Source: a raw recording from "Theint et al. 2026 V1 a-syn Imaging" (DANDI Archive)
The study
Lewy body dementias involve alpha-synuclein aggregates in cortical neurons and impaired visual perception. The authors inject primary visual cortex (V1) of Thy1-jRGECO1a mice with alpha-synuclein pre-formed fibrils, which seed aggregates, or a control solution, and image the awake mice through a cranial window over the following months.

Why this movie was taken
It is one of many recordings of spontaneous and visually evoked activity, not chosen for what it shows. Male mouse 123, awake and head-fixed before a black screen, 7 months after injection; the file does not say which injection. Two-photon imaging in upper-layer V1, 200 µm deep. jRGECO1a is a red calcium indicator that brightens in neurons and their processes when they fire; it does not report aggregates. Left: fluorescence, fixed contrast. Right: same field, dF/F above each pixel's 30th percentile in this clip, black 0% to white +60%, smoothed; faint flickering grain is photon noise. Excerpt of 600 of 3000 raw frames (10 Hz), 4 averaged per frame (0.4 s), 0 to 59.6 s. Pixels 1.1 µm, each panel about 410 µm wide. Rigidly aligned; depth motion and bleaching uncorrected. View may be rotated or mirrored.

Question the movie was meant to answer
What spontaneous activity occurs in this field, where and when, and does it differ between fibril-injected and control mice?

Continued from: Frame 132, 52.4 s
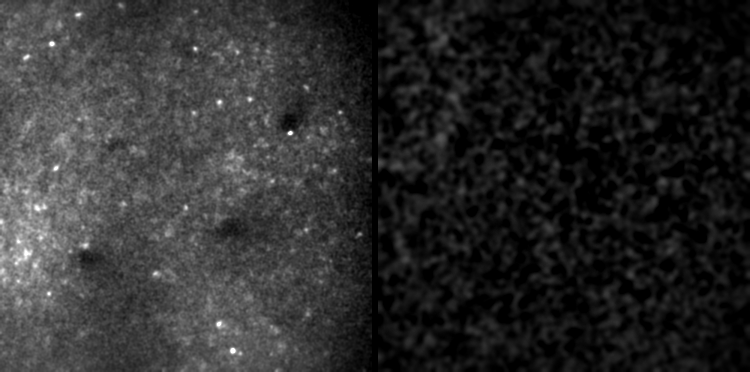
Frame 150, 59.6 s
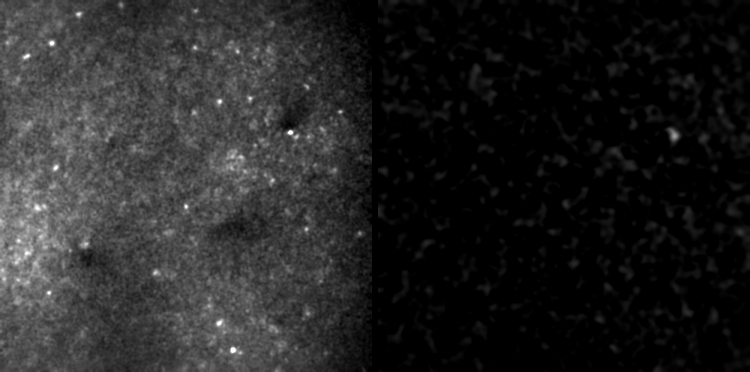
The patch shows one of its strongest single-cell events, then ends in quiet. At 55.6 s a rounded soma near the lower border rises to about 56% above baseline while the neuropil is only weakly raised, and falls to 17% at 56.0 s. It lies where weaker rises occurred at 19.6 and 51.2 s, so one neuron probably fires repeatedly, this time in a larger burst. Other cells fire briefly: the brighter-side cell of 8.4 s again at 52.8 s, one near the upper border at 54.4 s, one on the dim side at 57.6 s. At 58.4 s the central cell of 26.4 s rises weakly again.

Haze reaches about 4% at 54.8 and 58.4 s, and is about 2% below baseline at 59.6 s, as fluctuating shared input could produce; bleaching is too slow to explain that drop.

The last bright spot, at 59.6 s, sits a few micrometres from the bright punctum beside the dim-edge shadow. The tissue shifts sideways by less than 1 µm in that frame, which alone probably could not create a separate compact spot, so a cell firing is plausible, but the clip ends before any fade can be seen. Overall, sparse intermittent firing is clear here, but one mouse of unstated injection cannot show a fibril effect.

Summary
Layer 2/3 pyramidal neurons in V1 exchange input through a dense mesh of dendrites and axons. Spikes admit calcium, which jRGECO1a reports as a fast rise and, in Thy1 mice, a decay with a half-time of only about 110 to 180 ms (PMC6181368). With only a black screen in view, activity should reflect mainly recurrent, thalamic and arousal-related drive.

Over 59.6 s, this patch fired sparsely. Several dozen brief, soma-sized rises stood out from photon noise, with no matching dips. On average they appeared within one 0.4 s frame, kept about 40% of their local signal in the next and were nearly gone after 0.8 s. The strongest were a ring-shaped soma on the brighter side at 21.2 s (about 60% above baseline), a rounded soma near the lower border at 55.6 s (56%) and a ring-shaped soma on the dim side at 32.4 s (53%). No cell fired in a sustained way. The neuropil rose broadly many times by 3 to 7%, for example at 0.0, 11.6, 22.4, 28.8 and 32.4 s, usually for one or two frames. The clip ended almost silent.

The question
The movie answers the first part. Spontaneous activity is sparse and brief at scattered sites, on top of short, field-wide neuropil rises. More cells tended to fire when the neuropil was raised, as at 22.8 and 28.8 s, but the link was weak, and the cells of 21.2 and 37.2 s fired with the neuropil at or below baseline. Depth motion is not a good general explanation: vessel-like shadows changed no more than photon noise predicts, stable puncta showed almost no shared change and barely followed the haze, and events faded in place. The one-frame collapses also fit this indicator's speed. Mild movement in single frames cannot be excluded, and the spot at 59.6 s cannot be checked.

The fibril comparison is not answered at all: one mouse, injection unstated, no identified control, and aggregates are not labelled. In another fibril model, layer 2/3 cells of awake mouse somatosensory cortex fired more often nine months after striatal seeding (PMC8643497). This field had fewer clear events than five other recordings of the study, two of them from this mouse, but depth and indicator brightness also differ, so that comparison says nothing about injection.

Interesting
1. Several neurons fired repeatedly: beside the dim-side shadow (9.6, 14.0 and 47.6 s), near the lower border (18.0, 23.2 and 41.6 s; and, in another cell, 19.6, 51.2 and 55.6 s) and on the brighter side (19.6, 21.2 and 22.8 s). Positions repeated to within a few micrometres, and such repeats were far commoner than chance, so confidence is fairly high. Fixed cell masks over all 3000 frames would show whether a small group carries most spikes.

2. The neuropil rises are probably calcium in axons and dendrites, since they scaled with local neuropil brightness and the stable puncta hardly shared them, unlike a laser or light-leak change. Whether arousal drives them is a guess. Pupil and locomotion tracking would test it.

3. Many bright puncta kept their positions and brightness throughout. They are probably jRGECO1a held in lysosomes, which is known in other mice (PMC4846379, PMC6181368), or lipofuscin. A few lie inside cells that fired, as beside the dim-side shadow. Emission spectra, indicator-free littermates and post-mortem LAMP1 and phospho-synuclein staining would identify them.

